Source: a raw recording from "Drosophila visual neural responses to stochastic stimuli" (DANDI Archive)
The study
The authors image neurons of the motion-detection circuit in the optic lobe of living Drosophila during visual stimulation. They alter ion channel expression in single cell types to ask how input timing affects the speed tuning of the direction-selective cells T4 (light edges) and T5 (dark edges).

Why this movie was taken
It is a genetic control, going by its label (Mi1 driver, no manipulation), in a female fly. T4 and T5 express GCaMP6f, which brightens as calcium rises. Left panel: fluorescence at one fixed contrast. Right panel: change from each pixel's 25th percentile in this clip (dF/F), from -43.8% (black) to +526.3% (white), so no change is dark grey. The clip covers 0 to 59.69 s, the first 780 of 12762 raw frames, with 4 averaged per movie frame (about 0.31 s, assuming 13 Hz), so faster events are blurred. The session included isolated bars, but what was shown during this clip is not stored. Scale and orientation are unknown. Stored frames appear motion-corrected; black margins, jumps, stripes or uniform flicker may be artefacts. Bleaching is uncorrected. No structures are labelled.

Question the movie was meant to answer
Where and when, if at all, does calcium in T4 and T5 change in a control fly during a visual-stimulus session?

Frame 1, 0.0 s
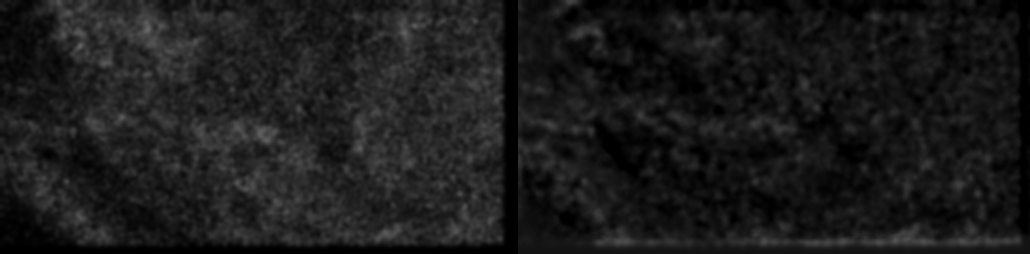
T4 and T5 neurons are at rest or only weakly active as the clip opens. Their GCaMP6f outlines a dim, broad neuropil with darker gaps, and the dF/F is close to each pixel's own low baseline, with only faint mottling that photon noise could explain. No process stands out as a calcium hotspot; the thin line along the field's edge is probably a motion-correction artefact.

From other work, each T4 cell collects input from several neighbouring columns in medulla layer 10, and each T5 cell does so in lobula layer 1. Mi1 is a major excitatory input to T4, carrying light increments; T5 gets dark-edge signals through Tm cells. Because inputs from adjacent points in space differ in timing and sign, motion in the preferred direction depolarises the cell, calcium enters, and GCaMP brightens. Axons of the four subtypes then sort by preferred direction into four lobula plate layers. The diffuse, unlabelled signal here could come from dendrites, axon terminals or both.

The study changes channels in single input types to shift their timing; this fly, with Mi1 unaltered, should show the normal response. A stimulus within the right receptive fields, moving the right way, would be expected to light up restricted patches rather than the whole neuropil.

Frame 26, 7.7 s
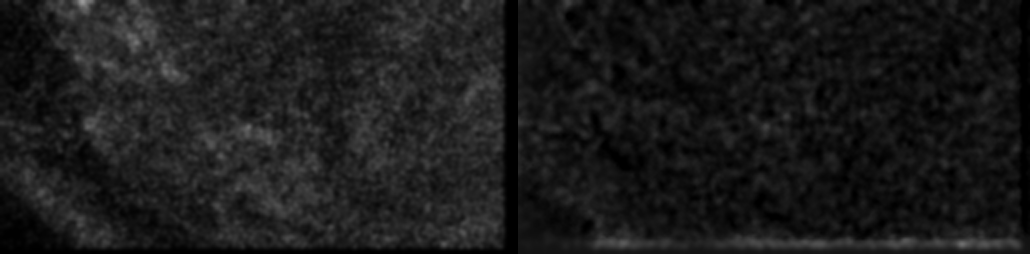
A group of T4/T5 processes probably had a brief, weak calcium rise early in this interval and then returned to rest. From about 0.3 s, GCaMP6f brightened in patches and fine strands on the side of the neuropil away from the dark gap, reaching a regional dF/F of about 45% near 0.9 s, above the surrounding mottling. It was almost gone by 2.5 s, and by 7.7 s dF/F is again near baseline.

Such a quick return suits brief calcium entry followed by clearance, as GCaMP6f typically decays within a fraction of a second to about a second. The regional pattern would fit cells sharing receptive fields or a preferred direction, perhaps driven by a passing edge, but no stimulus timing is available. The tissue also shifted slightly as the signal rose, and a small change in depth could bring strands into focus, so one episode is not conclusive.

A thin neurite in the dark gap is clearer at 1.2 and 6.5 s. The second time it lacks a matching neuropil rise, so focus or separate activity could explain it.

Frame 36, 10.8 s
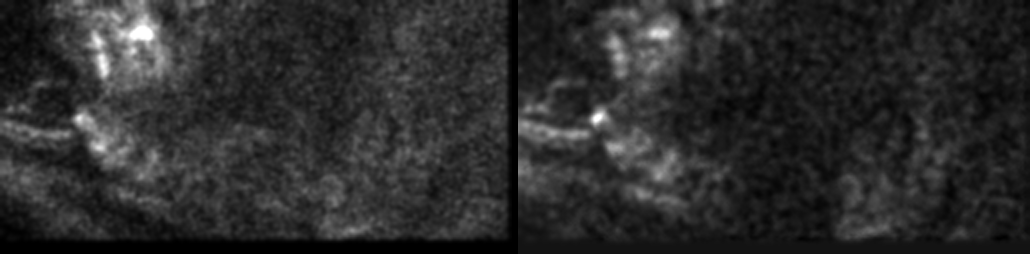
T4/T5 processes are now active in several places in turn, a stronger case for real calcium entry than the brief episode near 1 s. The neuropil stays quiet until 8.6 s. At 8.9 to 9.2 s a narrow column of processes far from the dark gap lights up, along with neurites and a band in and beside the gap. That column holds until about 10.2 s, then gives way to weaker, more diffuse signal. Meanwhile the neuropil bordering the gap climbs from about 9.5 s and is brightest at 10.8 s, including a knot near the end of a neurite.

Because these neuropils are retinotopic, the staggered patches would fit an edge or bar reaching different receptive fields in turn, though subtypes preferring different directions could also contribute. Bright neurites joining the neuropil suggest calcium rises in the connecting fibres too. The tissue probably shifted slightly from 8.9 s onward, which may have brought some strands into focus, but a slight shift would not explain one patch fading while another grows.

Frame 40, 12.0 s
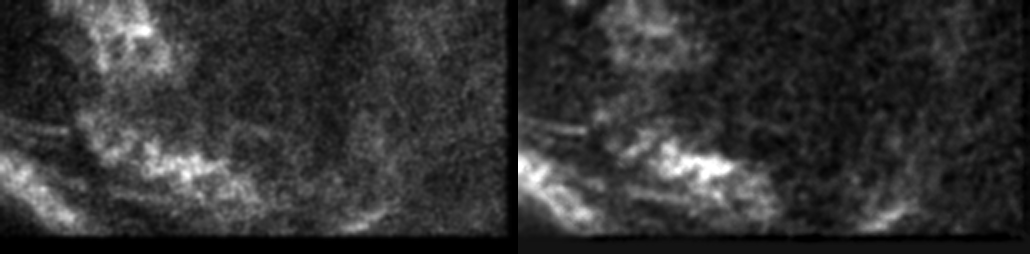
A wave of calcium is moving through the T4/T5 arbors, so neighbouring cells are probably being recruited in sequence. At 11.1 to 11.4 s, GCaMP6f is brightest in the neuropil strip close to the dark gap. By 11.7 s the bright clumps extend along the strip, and by 12.0 s the peak lies farther from the gap while the starting end, including the knot by the neurite, dims. In a retinotopic neuropil, this handover is what an edge or bar crossing adjacent receptive fields should produce. It strengthens the earlier moving-stimulus reading, although stimulus timing is still unknown.

The band across the gap rises again, weakly at 11.7 s and strongly at 12.0 s; it could be another layer or neuropil mapping the same visual space. A curved fibre at the strip's far end also brightens steadily, ahead of the advancing clumps, so not all activity follows one narrow front; it may carry signal from cells outside this plane.

The patch on the strip's other side stays active but becomes more diffuse. One of the paired neurites fades by 12.0 s, so a depth shift may contribute, but it would not readily explain the ordered advance, and much of the central neuropil stays quiet.

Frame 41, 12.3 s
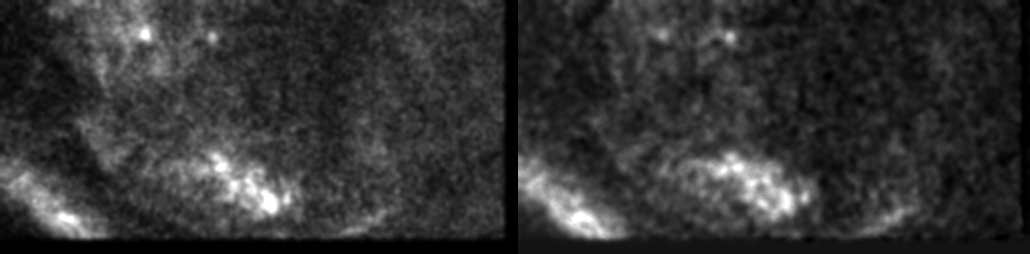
The calcium wave keeps travelling through the T4/T5 arbors. Within about 0.3 s, the peak of GCaMP6f in the strip moves farther from the dark gap into processes that were only weakly active at 12.0 s, while those behind it fall sharply. Each group therefore seems to be active only briefly, as expected if a moving edge or bar drives neighbouring receptive fields in turn. The active zone is now broken into clumps, perhaps dendrites or terminals of single cells or columns.

The band across the gap also shifts its peak, dimming at one end and brightening at the other, roughly parallel to the strip. This strengthens the idea that both map the same visual space, though which layers they are remains unknown.

The patch on the strip's other side largely subsides, leaving two bright puncta, perhaps varicosities or neurites in cross-section. The neurite in the gap also fades, by calcium clearance or loss of focus; a focus change alone would not easily explain the two parallel advances.

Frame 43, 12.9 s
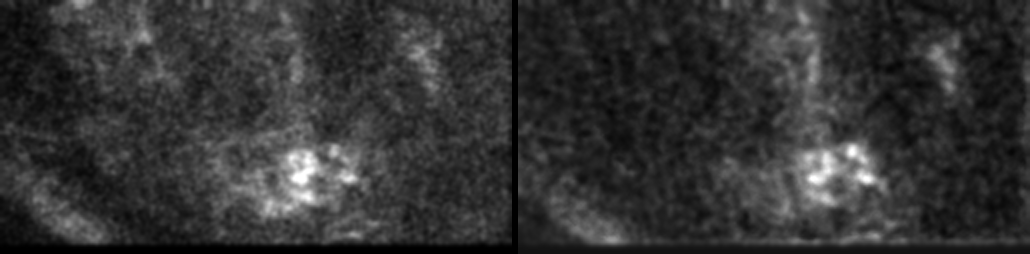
The calcium wave continues along the strip, recruiting T4/T5 arbors that were quiet at 12.3 s. The response is strongest at 12.6 s; by 12.9 s the peak has moved farther from the dark gap and weakened into a ring of bright clumps, with only a diffuse glow behind it. That trailing glow probably combines falling calcium with GCaMP6f's slow decay. The ring's dark spaces could be unlabelled processes or inactive neighbouring arbors.

Activity is also moving elsewhere. The two puncta fade, while a separate patch farther from the gap rises by 12.6 s and persists. At 12.9 s a faint column of processes appears above the active strip, possibly connecting fibres or another layer serving similar receptive fields.

The band across the gap dims, but its remaining activity keeps moving toward the same end: by 12.9 s that end is more than twice as bright as the one that led at 12.0 s. The parallel with the strip therefore still holds, as expected if both map the same stimulus. A slight lateral shift of the tissue is too small to explain these handovers.

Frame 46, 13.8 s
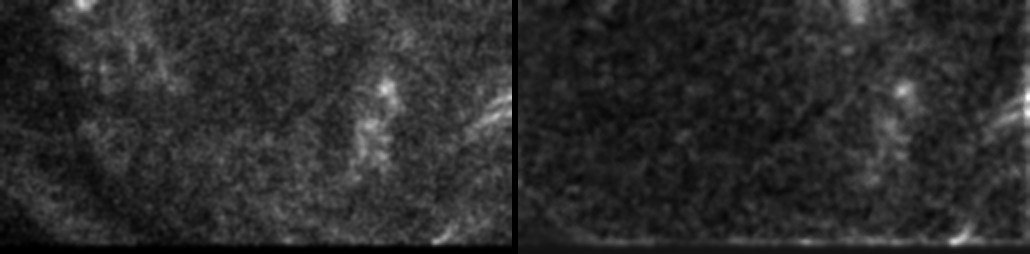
The calcium wave reaches the far end of the strip and then dies down. At 13.2 s GCaMP6f peaks in clumps just beyond the earlier ring while the ring's near half fades. By 13.5 s the active T4/T5 processes lie farther from the dark gap, beside a pair of bright puncta, and by 13.8 s most have dropped sharply. These processes still look fairly bright in raw fluorescence, so some of that is probably resting label rather than calcium.

The column above the strip strengthens at 13.2 s, with a thin strand reaching down to the active clumps, which supports connecting fibres. Its upper end also steps away from the gap, in line with the wave, so it probably shares similar receptive fields. The band across the gap is back near baseline.

Oblique neurites at the neuropil's far side appear at 13.5 s and brighten by 13.8 s. They may be the next cells recruited, or axons carrying the signal, but they lie at the field edge, where tissue shift could also reveal them.

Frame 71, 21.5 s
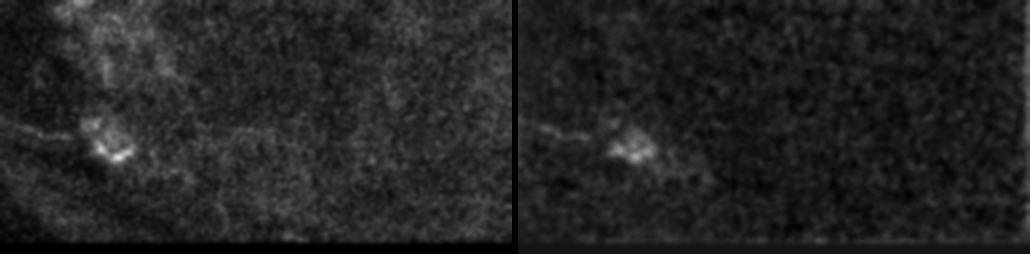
The calcium wave leaves the T4/T5 strip, and after a quiet spell activity returns at its starting end. At 15.1 s several oblique neurites at the far side are active while the arbors behind them are at baseline, favouring continued recruitment over a tissue shift alone. By 16.3 s almost everything is quiet.

From about 17.2 s GCaMP6f rises again in clumps bordering the dark gap, and from 17.8 s in the neurite crossing it. The clump nearest the gap peaks at about 18.8 s, when a strand and patch farther along the gap join briefly. It then holds a plateau and is still bright at 21.5 s, while its neighbour has faded, with no wave sweeping the strip.

A plateau of more than 2 s outlives a single GCaMP6f decay, so these cells are probably driven repeatedly or for longer, perhaps by a slow or local stimulus; spontaneous activity is also possible. The neurite brightens with the adjoining knot, suggesting they belong to the same cell or cells, although a shared focus change could contribute.

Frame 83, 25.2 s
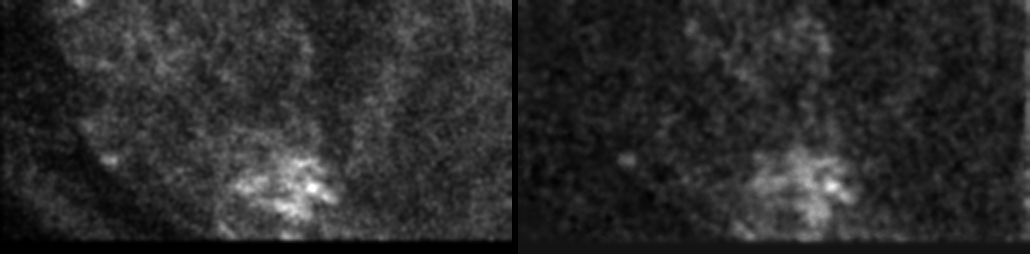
A second calcium wave now sweeps the T4/T5 strip, starting at the same end and travelling the same way as the wave at 11 to 13 s. The clump beside the dark gap first fades toward baseline, though it and its neurites stay faintly active until 23.4 s. By 24.0 s it flares again along the neuropil margin. By 24.6 s the peak has passed to a ring of clumps farther along, and by 25.2 s to a broader cluster beyond it, leaving only a punctum at the start.

A repeat of this ordered handover makes chance activity or refocusing less likely, and suggests an edge or bar again crossing neighbouring receptive fields. The neuropil above the strip responds in step: puncta near the gap at 24.0 to 24.6 s give way to diffuse activity farther away at 25.2 s, probably because both regions map the same visual axis. The band across the gap shows no clear rise this time, so its cells may need a different stimulus direction, polarity or position.

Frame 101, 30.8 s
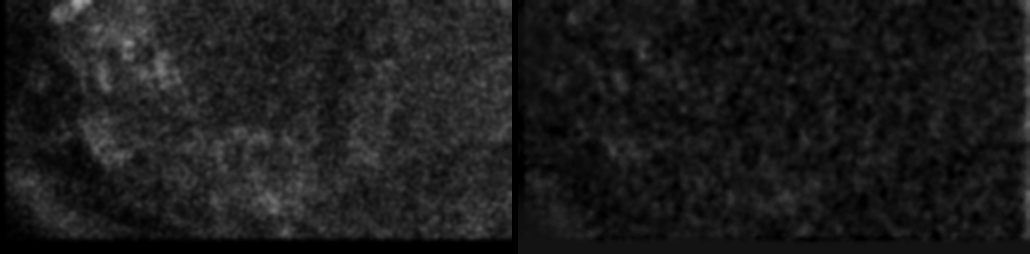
The second calcium wave runs off the far end of the T4/T5 strip by the same route as the first, and then the arbors return to rest. At 25.5 s, while the large cluster is still active, GCaMP6f rises in a clump and an ascending column beyond a darker cleft. The clump peaks by 25.8 s and is fading by 26.2 s, when the cluster has collapsed to a diffuse remnant. By 27.1 to 27.4 s only a weak oblique streak still farther from the dark gap stands out, and by 28.0 s little remains.

Oblique processes on the far side also joined late in the first wave, but the ones now active lie elsewhere and are much dimmer, so the two waves probably left the field through different cells. The cleft may separate two layers or bundles that map continuous visual space.

At 28.3 to 29.5 s, two puncta in the neuropil beside the gap brighten briefly without starting a wave, perhaps a weak local response or spontaneous activity. By 30.8 s clumps there are still visible in raw fluorescence but near baseline in dF/F, so they probably reflect mostly resting label.

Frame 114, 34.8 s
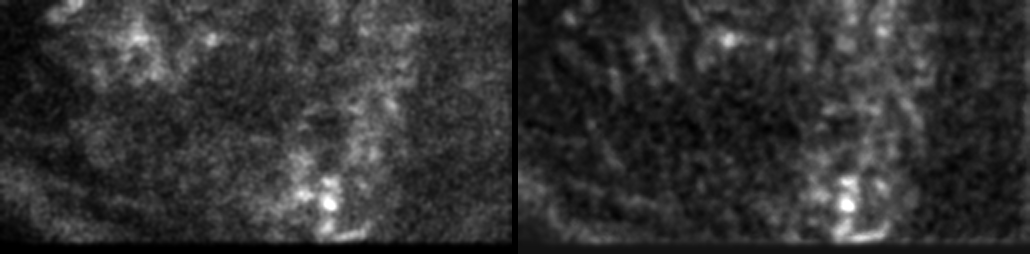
After about two quiet seconds, T4/T5 processes are recruited again, but this time the sequence starts on the side away from the dark gap. At 33.2 to 33.5 s GCaMP6f rises in oblique processes at the far side, close to those that responded last in the first wave. By 34.2 s they are fading and clumps at the strip's far end are active, so the signal has stepped toward the gap. This suggests an edge or bar entering from the other side of visual space, possibly driving subtypes with the opposite preferred direction.

By 34.8 s the advance gives way to broad activity: the clumps sharpen into intense puncta, a tall column above them lights up, and patches appear near the gap. The far-end clumps closely match those at 9.2 to 9.8 s, which came before a wave in the other direction. These cells therefore respond in both kinds of episode, and their activity alone does not reveal direction; a long edge or bar aligned with the column would fit both times. A depth shift may add to the broad activity, since a clump beside the gap loses raw fluorescence and strands in the gap appear, but it would not readily explain the strong puncta.

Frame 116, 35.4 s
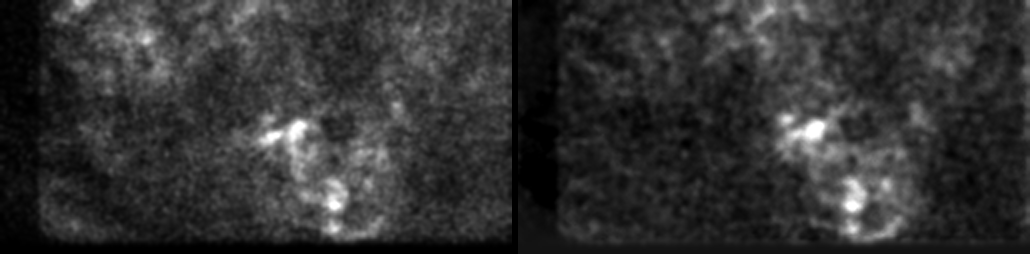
The calcium wave resumes its advance toward the dark gap, recruiting T4/T5 processes that lie between the strip and the upper region rather than within the strip itself. At 35.1 s GCaMP6f rises in an arc around a dark centre above the strip's far end; by 35.4 s the arc gives way to an intense clump and smaller neighbours on its gap-facing side. The dark centre does not move toward the gap, so the brain displacement that exposes a blank margin does not explain the advance.

The tall column above has largely faded, while a strand nearer the gap brightens. That partly restores the match between the two regions and suggests a brief response followed by cells with neighbouring receptive fields, as a moving edge or bar would produce.

Activity does not hand over completely: the puncta and curved neurite at the strip's far end stay bright for at least 0.6 s. Slow GCaMP6f decay, continued drive or additional subtypes could explain this. The faint strands in the gap disappear, probably partly through loss of focus.

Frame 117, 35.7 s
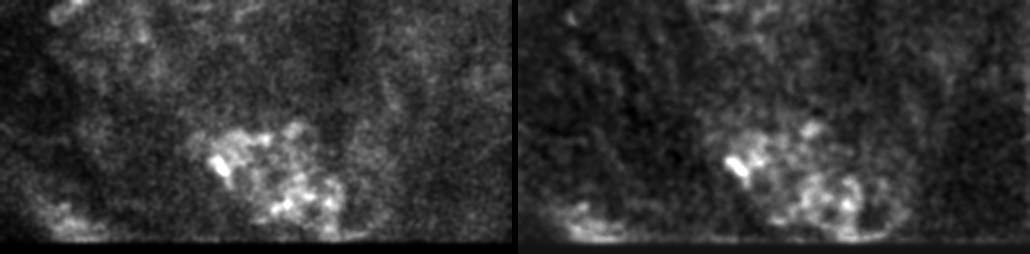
The reverse calcium wave takes another step toward the dark gap, and the T4/T5 arbors now respond on a broader front. Within 0.3 s GCaMP6f peaks in an elongated clump on the gap-facing side, while the clump that was brightest at 35.4 s dims sharply but stays in place. That handover argues for sequential recruitment rather than displacement, even as the brain shifts back from its earlier offset.

Below this front, a mesh of clumps lights up beside the lingering puncta and also extends toward the gap. It may be a second group of arbors with nearby receptive fields, following slightly behind, or a different subtype.

The band across the gap brightens strongly too. Because it responded in the first wave, which ran the other way, preferred direction alone cannot explain its silence in the second; it may mix subtypes, or stimulus polarity or position may have differed. Refocusing could add to its rise. The strand above the strip fades, so activity there is no longer clearly in step.

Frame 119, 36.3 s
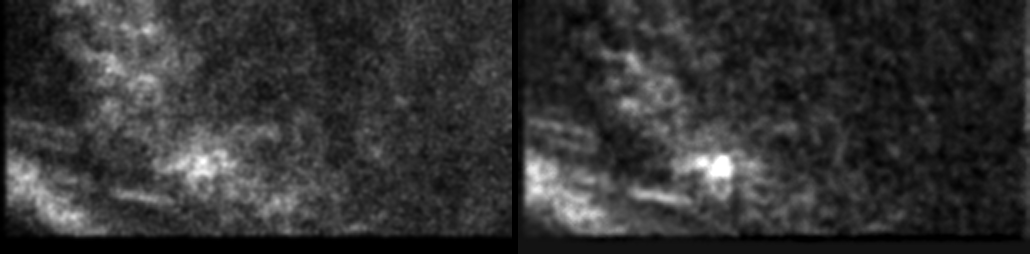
The reverse calcium wave is now nearing the neuropil margin beside the dark gap, as T4/T5 arbors farther back switch off. At 36.0 s the lower mesh has dimmed on its far side while puncta on its gap-facing side stay bright, so this second group is also being recruited in sequence. By 36.3 s those puncta fade and the main peak lies nearer the gap. The neurite in the gap shifts the opposite way, so displacement cannot explain the advance.

Patches above the strip brighten along the gap at 36.3 s, restoring the match between the two regions, probably after a delay. The band across the gap is strongest at one end at 36.0 s, and by 36.3 s its brightest part has moved toward the other. That reverses the order seen in the band at 12.0 to 12.9 s, as the strip's order is reversed too, so both probably map the same stimulus.

Neurites in the gap sharpen as the main clump becomes diffuse, so a depth shift probably contributes. Calcium in connecting fibres could also rise as the margin's cells respond, but the frames cannot separate the two.

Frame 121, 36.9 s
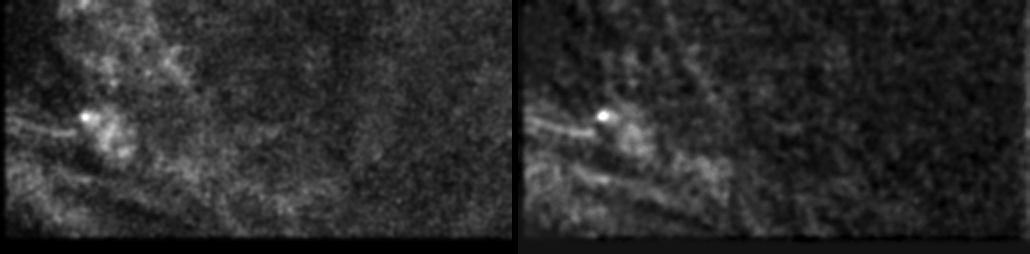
The reverse calcium wave reaches the neuropil margin beside the dark gap, where both forward waves began, and then subsides. At 36.6 s GCaMP6f rises in the margin's T4/T5 arbors while the main clump behind them weakens; by 36.9 s the margin is at its peak and the signal behind it has fallen by about half. This completes the crossing, as expected if an edge or bar drives the strip's receptive fields in the opposite order. The margin arbors look brighter in raw fluorescence than in dF/F, so resting label contributes.

A neurite in the gap flares near its end at 36.6 s, then dims as an intense punctum appears just inside the margin. The punctum could be a varicosity or a fibre entering the neuropil, but the frames do not show that the two join. The visible part of another neurite slides along its length, so changing depth probably contributes here.

The band across the gap and the patches above the strip also fade, in keeping with a shared stimulus leaving their receptive fields.

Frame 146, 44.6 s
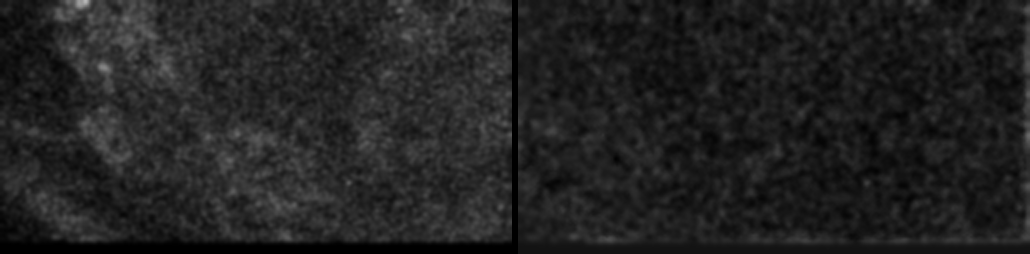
The reverse calcium wave ends in an uneven return to rest: most T4/T5 arbors recover quickly, but those beside the dark gap stay active for about five seconds. By 38.2 s GCaMP6f is near baseline across most of the strip, and the band across the gap has nearly recovered, while the margin is still raised. Its decline is not smooth. The punctum flares again at 37.8 s, to as bright as at 36.9 s, and the clump brightens slightly with it. Both then fade slowly until about 40.9 s. A second small rise in the clump at 41.2 s is gone by 42.8 s.

This tail is too long for one GCaMP6f decay, and the renewed rises suggest that calcium enters again rather than only clearing slowly. The same margin also had prolonged activity around 19 s, which points to repeated or sustained local drive, perhaps from a slow or lingering stimulus.

The paired neurites in the gap brighten with the margin at 37.8 s and again at 41.2 to 41.8 s. This supports the earlier suggestion that they belong to the same cells, although a shared focus change could contribute. A neurite faintly clear by itself at 43.4 s is weak evidence against that. By 44.6 s the field is at rest, and the margin's remaining raw fluorescence is mostly resting label.

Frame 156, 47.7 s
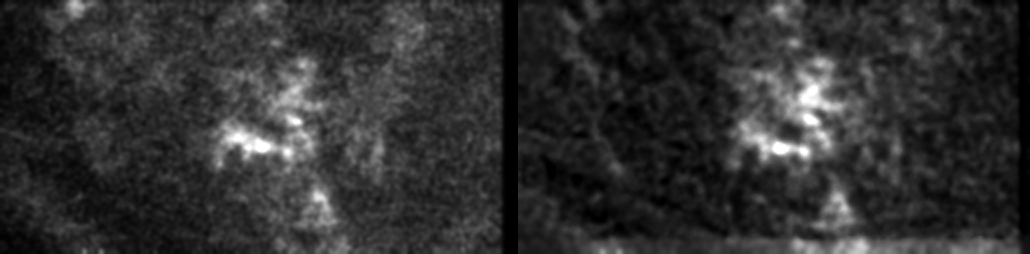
After about two quiet seconds, T4/T5 arbors begin a new calcium wave that again travels toward the dark gap, probably because an edge or bar has entered from the same side of visual space as at 33.5 s. It starts differently: the oblique processes that led the reverse wave show no clear rise. Instead, GCaMP6f brightens at 46.8 s in the top of a column above the strip, far from the gap, and fills down its length by 47.1 s. By 47.7 s that column is nearly at rest in dF/F, while intense branched clumps are active nearer the gap, with a smaller clump below them at the strip's far end.

The tissue has also shifted, but far less than the activity has advanced, and the old column remains faintly visible in raw fluorescence, so sequential recruitment is the better explanation. The branched clumps lie between the strip and the upper region, in neuropil that stayed much quieter during the forward waves, while most of the strip is silent. A different set of arbors is therefore carrying this wave. In the lobula plate, subtypes preferring opposite horizontal directions end in adjacent layers (PMC5582866), which is one possible reading; a stimulus of different position or polarity is another.

Faint strands along the gap appear with the shift and may not report calcium.

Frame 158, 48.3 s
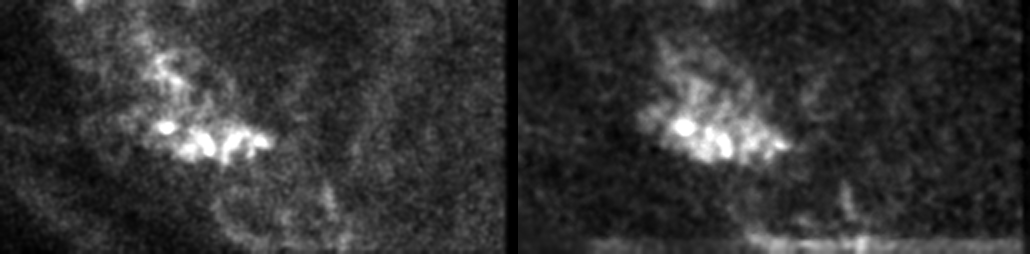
The calcium wave keeps moving toward the dark gap through the band of neuropil just above the strip, where T4/T5 arbors now respond strongly together. By 48.0 s the separate clumps have given way to one intense cluster, reaching the top of the dF/F range, probably because several neighbouring cells or columns are driven at nearly the same time. By 48.3 s it has broken into smaller clumps, while a punctum and arbors nearer the gap light up. The cluster's rear edge stays in place as it dims, so displacement cannot explain the advance; its lingering glow fits slow GCaMP6f decay.

The strip itself takes little part, with a mean dF/F of about 40% where the first forward wave reached about 140%. Two parallel bands of arbors can thus respond almost separately, so they probably differ in subtype, layer or stimulus preference.

Farther from the strip, the branched clumps fade by 48.0 s as patches nearer the gap appear, and these step closer again by 48.3 s. They remain in step with the main cluster, supporting one long edge or bar crossing shared visual space. The small clump farther back shrinks to a thin strand, probably as its calcium clears. The band across the gap has not joined.

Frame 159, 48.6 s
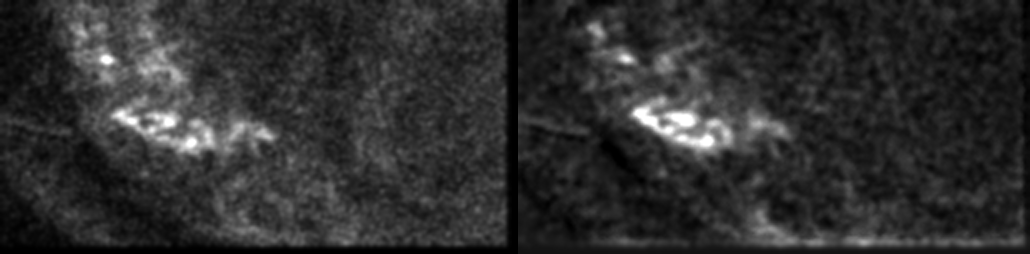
The calcium wave takes another step toward the dark gap, recruiting T4/T5 arbors near the gap-facing end of the same band above the strip as those behind them switch off. Within 0.3 s GCaMP6f peaks in an elongated mesh on the gap-facing side, while the clumps at the rear drop sharply but stay in nearly the same place, so sideways displacement cannot explain the advance. The mesh's dark holes are probably unlabelled or inactive processes between active dendrites or terminals. The mesh ends just above the margin clump that led the forward waves, and that clump rises only weakly.

The upper region stays in step: its patches weaken as two puncta light up nearer the gap, as expected if one long edge or bar crosses both.

Depth probably changed too. The intense punctum of 48.3 s is replaced by the mesh, the haze above the cluster falls away, a thin strand well behind the front vanishes, and a neurite in the gap appears. That neurite's dF/F therefore need not mean calcium entry. The band across the gap still shows no clear rise.

